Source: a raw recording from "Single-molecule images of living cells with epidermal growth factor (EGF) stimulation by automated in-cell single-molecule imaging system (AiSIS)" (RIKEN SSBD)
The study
An automated microscope finds, focuses and images serum-starved living CHO-K1 (Chinese hamster ovary) cells expressing human EGFR-GFP in a 96-well plate, while a robot adds EGF or mock solution.

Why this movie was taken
It is one of a collection with one short movie per well from the inner 60 wells (33 available), apparently imaged in sequence on one day, to record single receptors across many wells. This is one field from well F10 (inferred from the file name). Its EGF dose or mock treatment and the time since addition are unknown; the tag "AD" may mean after addition. No addition is recorded during the movie. Grey: EGFR-GFP in the basal membrane, TIRF, 488 nm. A spot may be one receptor, a cluster or unresolved neighbours. Single panel, 512 x 512 pixels, 0.072 µm per pixel (37 µm across); 100 consecutive frames, 33 ms apart, 0 to 3.3 s. Scaled to 8 bits (brightest spots may be clipped; brightness not comparable between movies), lightly smoothed, fixed contrast, no time binning or photobleaching correction.

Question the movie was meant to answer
How are EGFR-GFP spots distributed in the basal membrane, and how do their position and brightness behave over 3.3 s?

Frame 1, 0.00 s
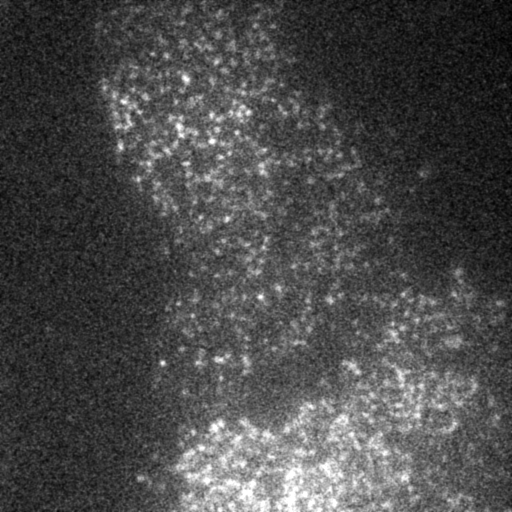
The basal membranes of what are probably two neighbouring CHO-K1 cells lie against the glass, each carrying human EGFR-GFP. EGFR is a receptor tyrosine kinase: from other work, EGF binding favours dimers and larger clusters, the kinase domains phosphorylate partner tails, adaptors such as Grb2 dock there, and clathrin-coated pits take up active receptors. Unliganded receptors mostly diffuse as monomers and transient dimers, slowed by the cortical actin and membrane domains. The movie tests how spots move and change brightness over 3.3 s; whether this well received EGF is unknown, so the frame cannot be read as resting or stimulated.

The upper cell holds receptors sparsely enough to show many separate spots, densest toward one flank and thinning toward the lower cell. The lower cell is packed so tightly that spots merge into a bright mesh, probably because it expresses more receptor, although closer contact with the glass would also brighten it in TIRF. A dim, spot-poor strip between them may be membrane lifted off the glass or a gap at the cell border. Spot brightness varies widely within the upper cell, so the brightest may be clusters, endocytic structures or unresolved neighbours; one still image cannot separate these.

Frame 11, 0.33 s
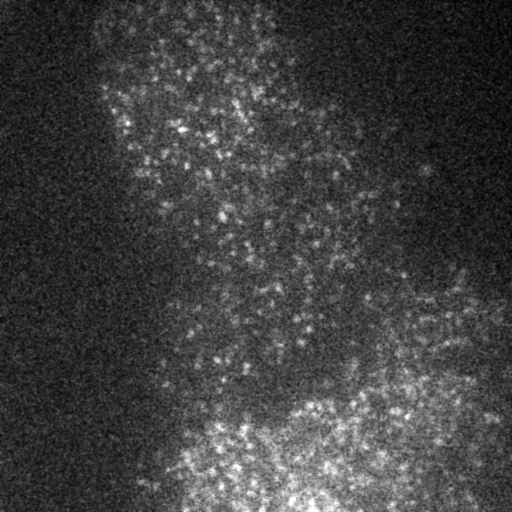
Receptors reshuffle within the membrane while both cells keep their outlines. In the upper cell most spots cannot be matched to their positions a third of a second earlier, as expected if many receptors diffuse: at rates reported for EGFR in other work, roughly 0.1-0.3 µm²/s, one would wander about half a micrometre, close to the spacing between neighbours. A few bright spots stay near their places, including some in the upper cell's dense flank and a small group near the border strip. These are probably receptors held by the cortex, clusters or coated pits, though a new arrival could replace a departing receptor.

Fluorescence falls progressively, most clearly in the lower cell, where the bright mesh thins and separate spots emerge. GFP photobleaching is the likeliest cause, since endocytosis would rarely clear so much receptor this quickly. The dim strip persists, so the receptor-poor or lifted zone is stable on this timescale.

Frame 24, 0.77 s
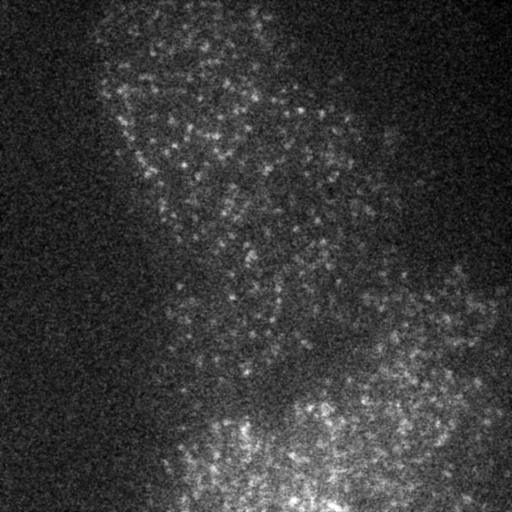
Receptors pause in the membrane for very different times. Near the dim strip, three spots in the upper cell hold almost the same places at 0.33 s; one is lost by about 0.57 s and a second by 0.63 s, but the third stays within about 0.1 µm of its position through 0.77 s. A bright spot in mid-cell also vanishes early in the interval. Photobleaching, diffusion away or an unresolved pair parting could explain each loss; endocytosis is less likely to clear neighbours so fast. Another spot beside the strip stays near its place throughout, as do bright groups along the lower cell's border, fitting receptors held in a cluster, coated pit or cortical compartment. In other cells, tracked EGFR switches between free and immobile states that last about half a second and one second (PMC4648588), so such a mixture is expected.

Fluorescence keeps falling in both cells, probably through bleaching, which leaves a row of spots along the upper cell's free edge more distinct. Receptors may be held there, or unbleached ones may diffuse in from the upper surface; this movie cannot separate the two.

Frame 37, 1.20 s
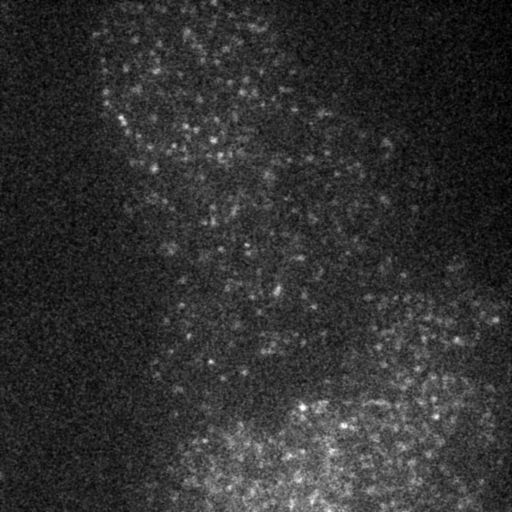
Receptors gather at some membrane sites even as total fluorescence falls, a change bleaching cannot produce. In the upper cell facing the dim strip, one spot has kept its place within about 0.1 µm since the start of the movie. A short line of fainter spots lies beside it at 0.77-0.87 s; by about 1.00 s the resident spot has become elongated, and by 1.20 s it is roughly 1.4 times as bright. A mobile receptor probably met or paused beside a held one. On the lower cell's border, a compact spot brightens at about 1.13 s and remains at 1.20 s while the group around it thins. Dimerisation, capture by a cluster or pit, or simple overlap within the resolution limit would look alike. The elongated shape favours unresolved neighbours, but small membrane movements toward the glass could also brighten a spot in TIRF.

The long-lived spot beside the strip stays put but dims, fitting held receptors losing GFP to bleaching. Along the upper cell's free edge the row breaks up, leaving a bright pair near its earlier place, so only part of that row seems firmly held.

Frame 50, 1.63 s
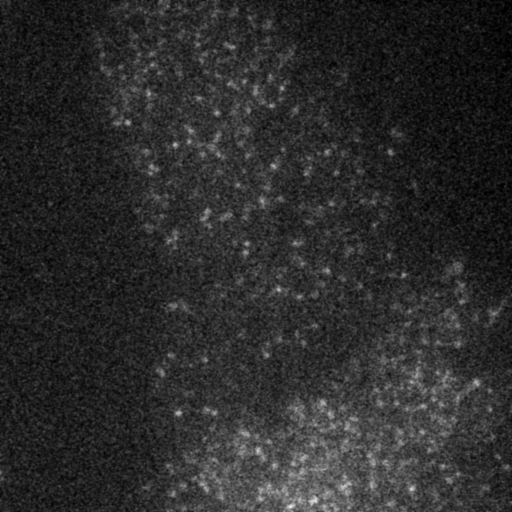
Receptor gatherings prove brief, while a few held sites keep or regain their receptors. On the lower cell's border, the compact spot has lost its brightness by 1.27 s, after about a tenth of a second, though a fainter group stays there. That favours a passing encounter or overlap over stable capture, with GFP bleaching or blinking as alternatives. The elongated spot facing the dim strip stays bright to 1.30 s, drops to background by 1.40 s, then returns by 1.53 s at the same point, within about 0.1 µm, near the brightness it had before its neighbour joined. So exact a return makes chance arrival unlikely. GFP blinking in a held receptor, or recapture at the same trap, fits better, and an all-or-none drop suggests one or very few fluorescent receptors instead of a large cluster.

A mid-cell pair and a spot nearer the lower cell's tapering end hold their places, and the spot beside the strip persists faintly. Cortical confinement, a cluster or a coated pit probably restrains these receptors. Along the free edge, one of the bright pair vanishes by 1.47 s and its partner remains. Both cells keep dimming, consistent with continued bleaching.

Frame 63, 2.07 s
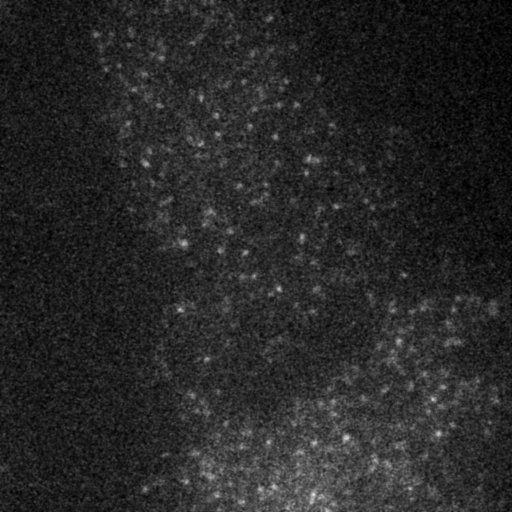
A small set of places keeps or regains receptors while most spots turn over. The upper-cell site facing the dim strip goes dark again at 1.87-1.97 s and regains its spot by 2.03 s, at the same point and similar brightness. A second all-or-none gap strengthens the case for a blinking GFP on a held receptor, or a trap that recaptures receptors.

Near the strip, the survivor of the earlier group of three had kept its place since the start of the movie, then disappears in about one frame by 2.07 s, as bleaching of a single GFP or sudden release would look. The spot nearest the lower cell's tapering end holds its position through brief dimmings, fitting restraint by cortex, cluster or pit. A bright site on the free edge stays strong to about 2.00 s and is weaker at 2.07 s. Beside the strip, the long-lived spot fades into haze.

The lower cell's border group brightens briefly at 1.77 s, another passing encounter or overlap. Continued bleaching probably thins its mesh, exposing interior spots, one recurring in place from 1.87 s. The hazy patch at the cell's tapering tip also fades, through bleaching or slight lifting from the glass.

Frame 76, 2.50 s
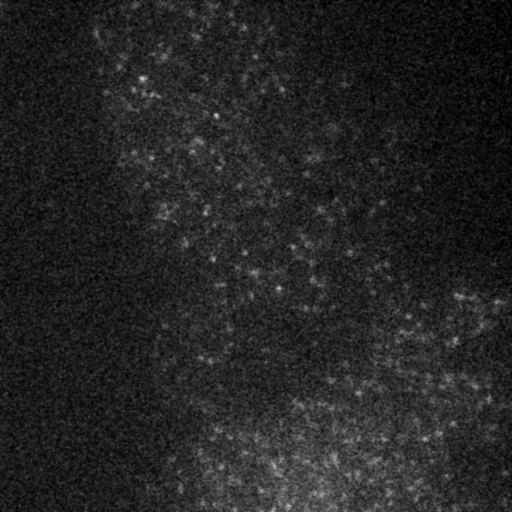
Mobile and held receptors now separate more clearly. A bright spot inside the lower cell shifts about 0.4 µm by 2.27 s, then weakens and is not distinct at 2.50 s. That step fits diffusion at the rates reported for EGFR in other work, though neighbours crossing in this dense membrane could mimic one moving receptor.

In contrast, an upper-cell spot facing the dim strip stays at one position throughout, as restraint by cortex, cluster or pit predicts. Another stays near its place in the strip toward the free edge, with a second beside it at 2.50 s, so at least that part is receptor-bearing membrane, not a bare gap.

On the lower cell's border, two close spots peak at 2.27 s and then fade; a brief gathering, overlap or a small membrane movement could do this. A spot in the upper cell's dense flank is bright at 2.43-2.50 s, while the mid-cell pair fades to haze. Overall dimming continues, probably through bleaching.

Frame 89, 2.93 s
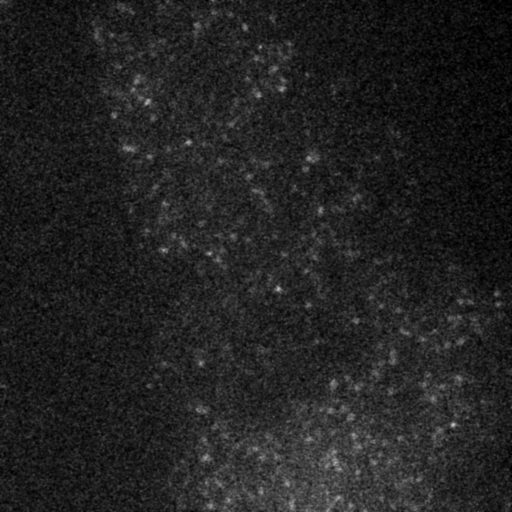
Held receptors stand out more clearly as the mobile ones around them turn over. The upper-cell spot facing the dim strip still keeps its position, now for nearly a second; free diffusion at reported EGFR rates would probably have carried it roughly a micrometre. A spot on this cell's thinner flank and one in the lower cell also keep their places despite flickering. Cortex, cluster or coated pit could hold them, and receptors may exchange at a site unnoticed.

In the dense flank, a bright pair peaks at about 2.63 s, then dims while the site stays occupied. A cluster farther along that edge brightens at 2.57 s and disperses by 2.73 s, while the lower cell's border row also breaks up, fitting brief encounters or overlap.

The spot in the strip near the free edge persists but its neighbour is gone, and another spot is distinct there from 2.80 s, supporting receptor-bearing membrane. Both cells dim slightly more, probably through continued bleaching.

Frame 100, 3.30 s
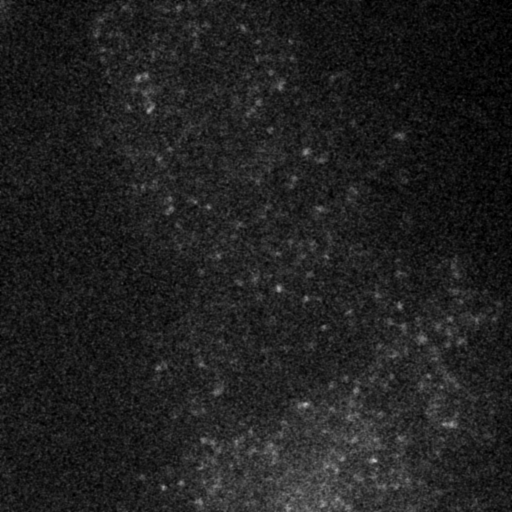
Held receptors outlast their mobile neighbours to the end of the movie. The upper-cell spot facing the dim strip keeps its place and brightness through 3.30 s, although fluorescence in both cells has fallen to roughly a quarter of its starting level. That fits a held receptor whose GFP survived, or a site that exchanges receptors; cortex, cluster or coated pit could restrain it. The strip spot near the free edge also stays and dims only at the end. On the upper cell's thinner flank, the held spot weakens and elongates by about 3.10 s, and a bright spot then lies about half a micrometre away to 3.30 s. A held receptor may have come free and paused again, or another arrived as the first bleached.

Elsewhere, at the upper cell's thin outer margin a spot emerges from about 3.13 s and peaks at 3.23 s. A spot on the lower cell's border stays near one place from 3.13 s and is brightest at 3.30 s. A lower-cell site that was bright at 2.93 s dims without vanishing and is brighter and elongated at 3.30 s.

Over 3.3 s, visible spots in the upper cell fall to about a third while their typical brightness drops only about a quarter, as bleaching of individual GFPs predicts. The basal receptors form a mostly mobile population with a few long-lived sites. Without a known treatment, neither behaviour can be attributed to EGF.

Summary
EGFR is a membrane receptor tyrosine kinase. In other work, EGF favours its dimerisation, phosphorylation, adaptor docking and uptake through clathrin-coated pits. This movie shows only where EGFR-GFP lies in the basal membrane and how it moves, not its activity.

At 0.00 s the upper of two probable CHO-K1 cells carries sparse receptors, densest along one flank, while the lower is packed into a bright mesh. By 0.33 s most spots no longer match their earlier positions, as diffusion predicts. Brief gatherings follow, including one on the lower cell's border at 1.13-1.23 s. A lower-cell spot shifts about 0.4 µm by 2.27 s. A few sites keep receptors: one upper-cell site facing the dim strip holds a spot at the same point from 0.00 to 3.30 s, apart from two dark gaps of about 0.15-0.2 s, and another near the strip lasts from 0.00 to 2.03 s. Cortex, clusters or coated pits could hold them. Fluorescence falls to roughly a quarter, probably through GFP bleaching, since whole spots are lost while spot width hardly changes. The outlines barely change, so cell movement explains little of the turnover.

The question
The movie answers the question partly. Distribution is clear at 0.00 s: receptors are uneven within the upper cell, much denser in the lower cell and scarce in the strip between them. Position: about one in five of the brighter upper-cell spots still has a spot within 0.2 µm after 0.33 s, against under one in ten by chance. Linked upper-cell spots move at about 0.1 µm²/s on average, and about a quarter hardly move; this is approximate because links can join neighbours or miss fast receptors. Correlation spectroscopy gave 0.11 µm²/s for EGFR-eGFP in the upper membrane of resting CHO cells (PMC6650801). Brightness falls overall, mainly by loss of whole spots, with local rises at 1.00-1.20 s and 3.13-3.30 s. Receptor number per spot and true dwell times remain unresolved because spots overlap, blink and bleach. With treatment unknown, no EGF effect can be judged.

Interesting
1. One upper-cell site facing the dim strip holds a spot at the same point, within about 0.1 µm, for about 90% of the movie. It goes dark at about 1.37-1.50 s and 1.87-1.97 s and returns each time at similar brightness. A single held receptor with a blinking GFP, or a trap that recaptures receptors, could do this; a fluorophore stuck to the glass is not excluded. Confidence is high that the site is real, moderate that the same receptor stays. Two-colour TIRF with clathrin or actin markers, plus a steadier dye on the receptor, would test it.

2. Receptors line the upper cell's free edge in a row at 0.77 s, which later breaks up. The edge may trap receptors briefly or receive unbleached ones from the upper surface. Confidence is low, since chance alignment or closer glass contact could look alike. Edge-masked photobleaching and a uniform membrane marker would separate these.

3. The upper cell's thin outer margin has faint signal at 0.77 s and distinct spots nearby at 1.63 and 3.30 s. A small protrusion may repeatedly hold receptors or touch the glass. Confidence is low to moderate. A membrane dye with interference reflection imaging would test contact against receptor arrival.

